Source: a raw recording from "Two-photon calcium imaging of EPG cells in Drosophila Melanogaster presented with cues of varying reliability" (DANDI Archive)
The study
The authors image EPG neurons, the head-direction (compass) cells of the Drosophila central complex, while flies receive direction cues of varying reliability. They ask how cue reliability shapes the head-direction signal, and how cues are combined and learned.

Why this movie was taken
It is an open-loop trial. A bright vertical stripe rotates around a head-fixed adult female (fly 68, 60D05/GCaMP7f) walking on an air-supported ball, regardless of her turns. Stripe speed, direction and position are not recorded. GCaMP7f brightens with calcium. The protocerebral bridge, a row of glomeruli, runs across the frame; each half maps the full circle of directions. Top: fluorescence, mean of 12 planes. Bottom: rise above each pixel's 20th percentile in the clip, where leftover movement also shows. 138 frames, two volumes averaged in each, about 0.22 s apart, 0 to 29.88 s. Motion-corrected in plane; orientation may be rotated or mirrored; no scale. Cumulative heading stays within about 30 degrees of the start until 16 s, nearly constant from 10 to 15 s, then reaches -252 degrees by 27 s.

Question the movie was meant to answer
Where along the bridge is calcium raised, and does its position or strength change over time while the stripe rotates and the fly stands or turns?

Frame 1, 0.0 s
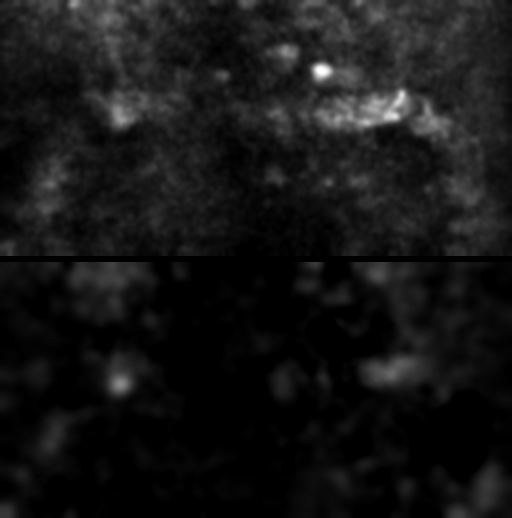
The EPG neurons are the fly's compass. Each has dendrites in one wedge of the ellipsoid body and sends an axon to one glomerulus of the protocerebral bridge, so the ring of headings is laid out twice, once in each half. In other work, local excitation and broad inhibition sustain a single bump of activity on the ring, which reads out as one peak per bridge half. Self-motion signals shift the bump as the fly turns, and visual inputs through ring neurons anchor it to landmarks. Here the stripe rotates independently of the fly's turns, so the two cues can conflict, and the bump's movement may show which one dominates.

At the start, GCaMP7f reports raised calcium at two main sites, a compact patch in one half and a broader one in the other, each roughly midway between midline and lateral tip. That fits the paired copies of one heading bump, though the rise is modest and a single frame cannot prove it. The second half is brighter overall, but its medial stretch barely exceeds its own baseline, so that brightness probably reflects resting signal or expression more than current activity. The intense spot beside the bridge likewise shows no rise, and may be a cell body or neurite.

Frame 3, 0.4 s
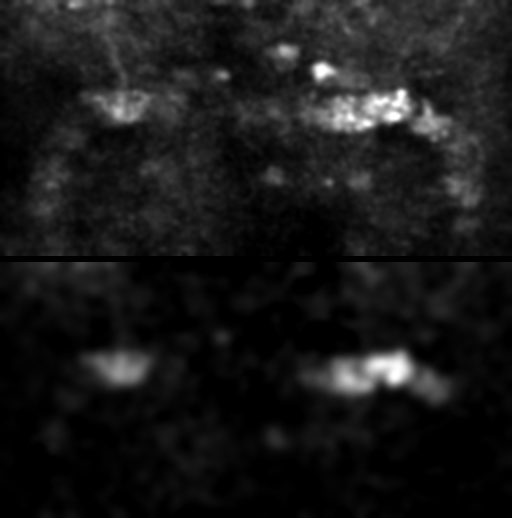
The EPG bump strengthens in place: calcium climbs in both halves of the bridge at once, step by step over 0.4 s, at the sites already active. Because the halves rise together, the cause is probably shared, with EPG neurons of the same few ellipsoid-body wedges firing more and driving both copies, which supports the single-bump reading. In the brighter half, two strong adjoining patches, probably neighbouring glomeruli, are flanked by weaker activity on both sides; the other half shows one compact, smaller rise. The medial part of the brighter half now exceeds its baseline, so its glow is not only resting signal.

The peaks have not clearly moved, so this is a gain in amplitude more than a rotation. In other work bump amplitude grows with turning speed (PMC9729112); whether that applies here is unknown. Part of the first step is probably the brain settling, because the intense spot and smaller spots off the bridge also brighten. The second step is more local: the central glomeruli gain about 15 to 20% while the lateral tip of one half and the midline end of the other dim.

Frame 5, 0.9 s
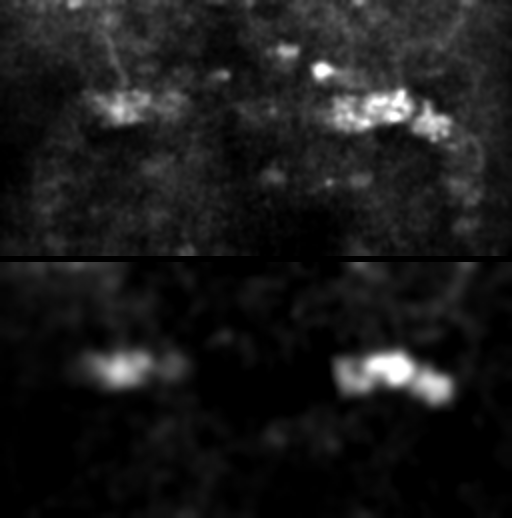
The EPG bump starts to rotate, shifting by less than one glomerulus. In the brighter half, calcium falls on the medial side, where the weak medial flank drops to baseline and the next patch dims, while the lateral glomerulus climbs steadily over 0.5 s. In the other half, a new patch appears on the midline side of the main peak. Activity thus moves the same way along the bridge in both halves, toward the midline in one and away from it in the other. A single bump moving around the ring predicts this, because the two heading maps run in the same direction along the bridge; a simple gain in strength would not drain one flank while filling the other.

The strongest glomerulus in each half still holds the peak. EPG neurons ahead of the bump are probably being recruited while inhibition silences those behind, with GCaMP7f decay making the trailing edge lag. Since heading stays within about 30 degrees, either the stripe or a small turn could drive this.

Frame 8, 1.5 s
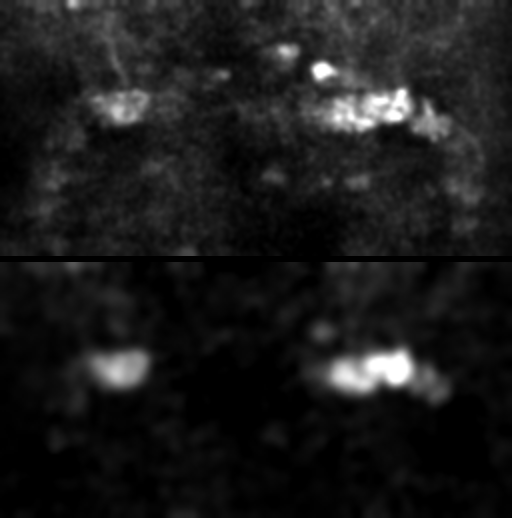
The EPG bump reverses, sliding back by less than one glomerulus. In the brighter half, calcium falls in the lateral glomerulus, most sharply at the end, while the patch on the midline side of the peak climbs over about 0.6 s and a faint rise spreads still further medially. In the other half, the patch recruited earlier on the midline side fades to baseline. Both copies therefore retrace their path together, which again fits one bump on the ring. The falling flank partly reflects slow GCaMP7f decay, but the rising flank requires renewed EPG activity.

The strongest glomerulus in each half keeps the peak, so the bump is rocking around one heading rather than sweeping the circle. A stripe rotating steadily in one direction would not by itself explain the reversal. Small turns, an opposing pull from self-motion, or drift within the network could, but none can be singled out here. The intense spot's late, slight rise may be residual movement.

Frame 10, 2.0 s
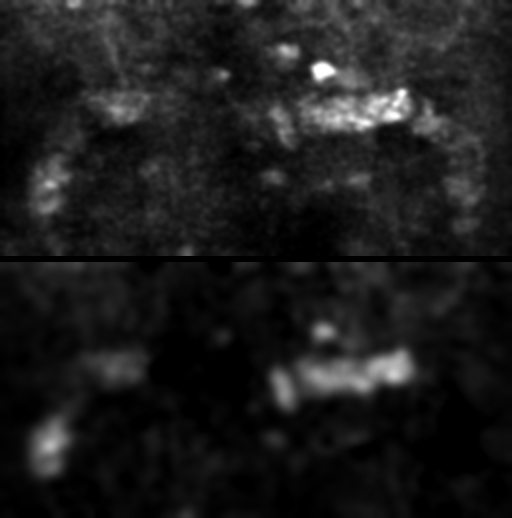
The EPG bump now travels well beyond its starting sites, continuing the last shift in the same direction by a further glomerulus or so. In the brighter half, calcium drains from the lateral flank and the strongest glomeruli dim, while activity spreads medially and a narrow glomerulus nearer the midline lights up. In the other half, the original patch fades and a glomerulus toward the lateral tip takes over the peak. This matched displacement again fits a single bump moving on the ring. It could be the outer limb of a wider swing about one heading or the start of a full circuit: the lateral tip of the brighter half and the glomeruli nearest the midline in the other remain silent.

The old sites remain active, so the activity is broader and weaker at its peak. GCaMP7f decay may leave a trail behind a moving bump, but the dim gap in the second half also allows one bump to fade as another grows. Adjacent glomeruli represent headings about 45 degrees apart, so with heading this stable the rotating stripe is a likely driver, though network drift remains possible.

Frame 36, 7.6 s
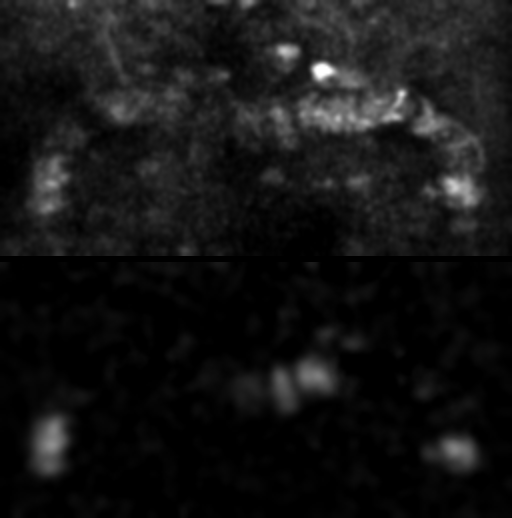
The EPG bump changes from rocking to circling. It first swings back, re-forming on the central glomeruli of both halves by 3.1 s, then out again to the midline end of the brighter half and the lateral tip of the other by 3.9 s. Through both swings the remaining third of the ring stays silent. Activity reaches the brighter half's lateral tip only from about 4.1 s, and calcium there stays raised to 7.6 s.

From 5.9 to 7.6 s the bump makes roughly a full circuit. It leaves the midline end, wraps to the lateral glomeruli by 6.3 s, spreads medially through 7.2 s and is back at the midline end by 7.6 s, with the other half matching. Its last step is abrupt: strength collapses at 7.4 s and the glomeruli between are hardly recruited, so one site probably fades as the other grows. In other work flies are assumed unable to see a bar directly behind them (PMC9729112), which could leave such a gap. Heading stays within about 30 degrees, so self-motion predicts little rotation, and the stripe probably drives the compass through ring neurons, though its position is unrecorded.

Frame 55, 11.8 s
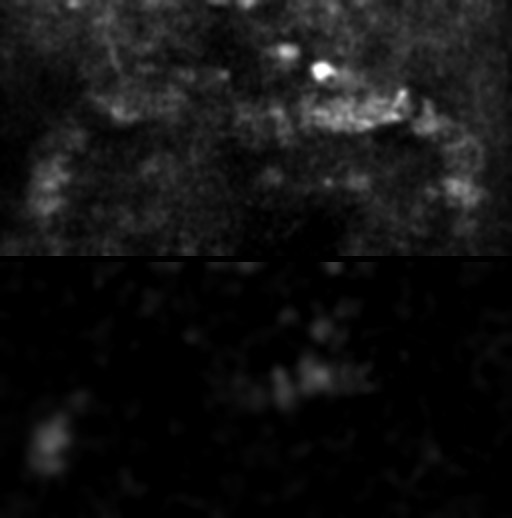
The EPG bump circles the ring again while the fly's heading is nearly constant from 10 s, so turning can hardly be what drives it. Between 9.8 and 11.8 s, calcium in the brighter half leaves the midline end, wraps to the lateral tip, then sweeps back toward the midline. In the other half, it leaves the lateral tip, reappears near the midline and travels outward. The direction and roughly 2 s circuit match the earlier one. This repeatability favours the rotating stripe, probably acting through ring neurons, over random network drift, although the stripe's position is unrecorded.

The bump again moves unevenly, dimming and broadening near 10.3 s, strengthening by 10.5 s and then fading. By 11.8 s it occupies nearly the same glomeruli as at 9.8 s, but more weakly. Weaker stripe-evoked drive, conflict with self-motion signals or reduced arousal could lower its strength; these frames cannot separate them. The position code therefore persists even as its amplitude drops.

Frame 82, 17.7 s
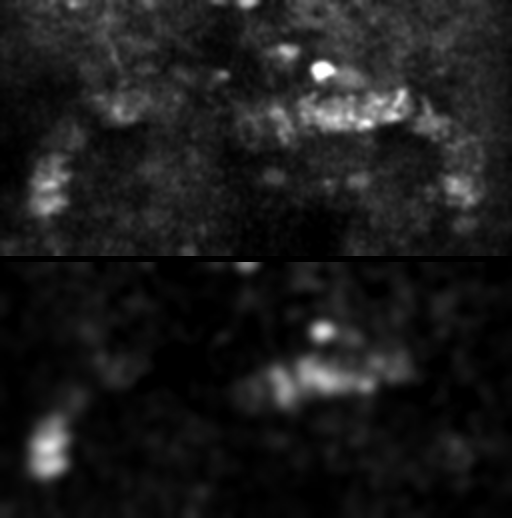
The EPG bump becomes much stronger as the fly starts to turn at about 16 s, while its movement keeps a roughly 2 s period. Through 15.7 s it is weak, with its lowest peaks near 14 s; between 16.1 and 16.6 s calcium in the central glomeruli of the brighter half nearly triples, with a matching peak in the other half. By 17.4 s it is back at the sites it held at 11.8 s, now about three to four times stronger, so the gain is not just a change of position. In other work bump amplitude rises with turning speed (PMC9729112), so turning or arousal probably raises EPG drive here. The turn averages only about 25 degrees per second, against roughly 185 for the bump, so the stripe still probably dominates.

From 16.4 to 17.4 s the bump moves in the forward direction, but at 17.7 s the central glomeruli of both halves begin to rise again before the midline end has faded. That spread may be a brief pull from self-motion or a second site starting to grow. The intense spot rises again and stays up as the bump moves; it had risen by a similar amount during 2 to 4 s. It could be a neurite or cell body activated more slowly than the bridge, or movement.

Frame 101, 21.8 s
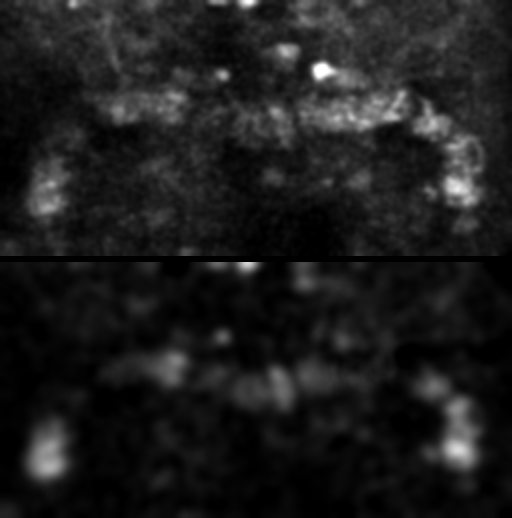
The stripe-like circuit of the EPG bump persists, with the same direction and roughly 2 s period, even though the fly has been turning since about 16 s. From 19.8 to 21.8 s, activity in the brighter half sweeps from the lateral tip to the midline end and wraps back, while the other half passes it from near the midline to its lateral tip. If turning averages 20 to 25 degrees per second, adding it to the stripe's motion would change the period by only about a tenth, near the sampling limit, so a small self-motion contribution cannot be excluded.

The bump is strong and compact at 20.1 s, weak and split at 20.9 s, then lingers at the midline end until 21.6 s. Meanwhile the central glomeruli there fall to or below baseline, consistent with broad inhibition silencing EPG neurons opposite the bump. The dim crossings again suggest one site fading as another grows. The intense spot no longer rises, so its activation at 17.7 s was transient or movement, not part of each circuit.

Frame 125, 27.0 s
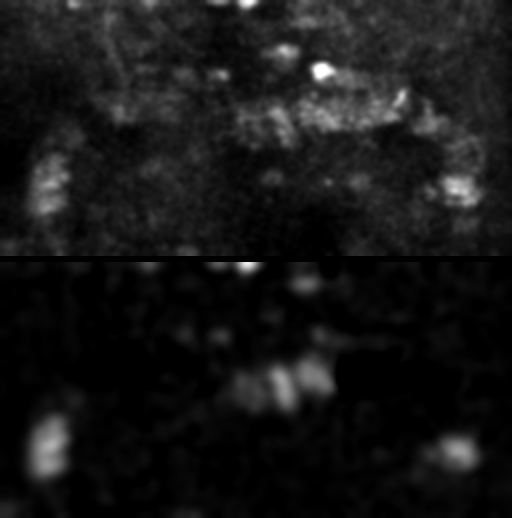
The EPG compass keeps its roughly 2 s rhythm although cumulative heading has reached about -252 degrees, but the bump no longer always completes a circuit. From 22.0 to 23.3 s it sweeps strongly and smoothly forward, from the lateral glomeruli of the brighter half through the centre to the midline end, with the other half matching. At 23.8 s activity lies at several sites at once before lateral and central glomeruli take over. The next forward sweep reaches the midline end and the opposite lateral tip by 25.1 s, and the bump lingers, then wraps to the complementary ends by 26.2 s.

It then returns to the midline end by 27.0 s with the central glomeruli scarcely recruited. Activity at 26.4 to 26.6 s is dim and broad, while the outermost glomerulus and those nearest the midline in both halves stay raised. So the bump either slid partly back the way it came or faded and regrew. The unchanged rhythm still favours visual pacing. The outermost glomerulus of the brighter half stays intense without an equally strong partner, so the copies are not identical; uneven labelling, additional inputs or slow calcium clearance could explain this. Central glomeruli below baseline at 27.0 s fit broad inhibition.

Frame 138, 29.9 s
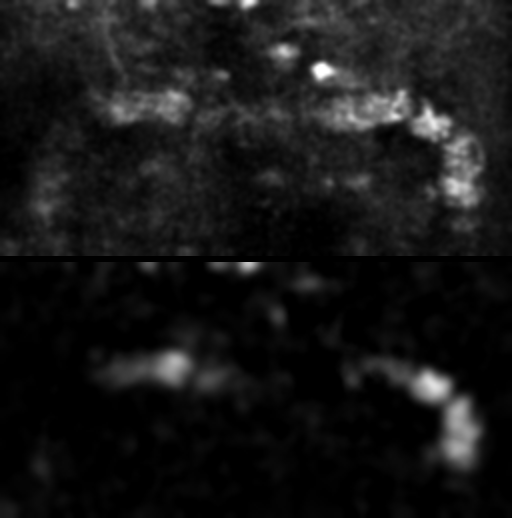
The EPG compass completes one more cycle of roughly 2 s, with activity at 29.9 s back in almost the same glomeruli as at 27.9 s, slightly weaker, but the bump appears to rock or jump between two sites more than to circle. In the brighter half, the lateral bump edges medially by 28.1 s, yet at 28.4 to 28.6 s both bridge halves fall to dim, spread activity. The outermost glomerulus meanwhile brightens against the direction of travel, then fades as the midline end and the other half's lateral tip grow to a peak at 29.2 s. The wraps from the midline end to the lateral side, by 27.9 s and again by 29.9 s, are clearer.

The central glomeruli that a forward circuit would cross stay near baseline at 28.6 s and are well below it by 29.2 s. Within the midline cluster the lateral side fills slightly first, a weak hint of forward motion, so a jump or a partial backward slide via the tip is at least as likely. Stripe-driven input probably builds a new bump while inhibition extinguishes the old one. This repeated, uneven cycle supports visual pacing, without proving smooth tracking of an unrecorded stripe.

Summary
EPG neurons hold the fly's heading as one activity bump on the ellipsoid-body ring, copied into each half of the bridge. In other work, excitation and broad inhibition maintain the bump, self-motion shifts it, and ring neurons anchor it to landmarks. Here the bump moved with a rhythm of about 1.94 s throughout, some 15 cycles, but did not circle throughout. Until about 4 s it rocked between central sites and the midline end of the brighter half, and the rest of the ring stayed silent. Forward circuits followed, clearest from about 6 to 23 s: from the lateral tip to the midline end in the brighter half, from near the midline to the lateral tip in the other, then wrapping. After about 26 s it again rocked or jumped, now between lateral sites and the midline end.

Peaks were strong until about 7.5 s, weaker from about 8 s and weakest near 14 s. They recovered between 16.1 and 16.6 s, as turning began. Rotation during stable heading points to the stripe, probably acting through ring neurons.

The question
This movie answers it partly. Calcium rises at matched sites in both halves, and position changes: central sites at 1.5 s, the midline end and opposite lateral tip at 7.6 s, and the complementary ends at 29.9 s. At 21.8 s activity is split between these sets. Strength also changes, in both halves. Low strength overlaps the constant-heading period but begins before 10 s, so turning is not a complete explanation, although bump amplitude rises with turning speed in other work (PMC9729112). A second open-loop trial of this fly has almost the same period (1.90 s) with the bump travelling mostly the other way, and another fly shares it (1.90 s). A further trial of that other fly runs about three times slower, at 5.7 s. A rhythm shared across animals and changed in threes is probably set by the stripe. Without stripe position, tracking accuracy and lag cannot be measured, and forward walking is unknown.

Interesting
1. Turning left little trace in bump timing. Seven cycles took 13.4 to 13.7 s both before and after about 15 s, yet fully adding the turn to the stripe's motion should shift phase by about two-thirds of a cycle. The small slip against a 1.90 s clock, about 0.3 cycle over the clip, is steady and starts before the turn. Vision may override self-motion. Moderately sure, assuming constant stripe speed; test with logged stripe position, darkness and turns in both directions.

2. The bump often dims and splits between sites (7.4, 17.9, 20.9, 28.4 s), so it may jump as one site is suppressed and another grows. The stripe passing unseen behind the fly could cause this. Low to moderate confidence, because GCaMP7f decay blurs fast motion. Faster imaging or voltage recording at several stripe speeds, with logged stripe position and ring-neuron silencing, would test this.

3. The part of the ring that the bump visits changes. The brighter half's lateral tip was skipped before 4 s, and its central glomeruli were barely used after about 26 s and fell below baseline, while the rhythm held. The stripe's mapping onto the compass may have shifted, perhaps through visual plasticity, or inhibition of those wedges may have deepened. Low confidence, from one trial and with slow brain movement possible; track the offset from a logged stripe over longer trials, with and without blocking plasticity.

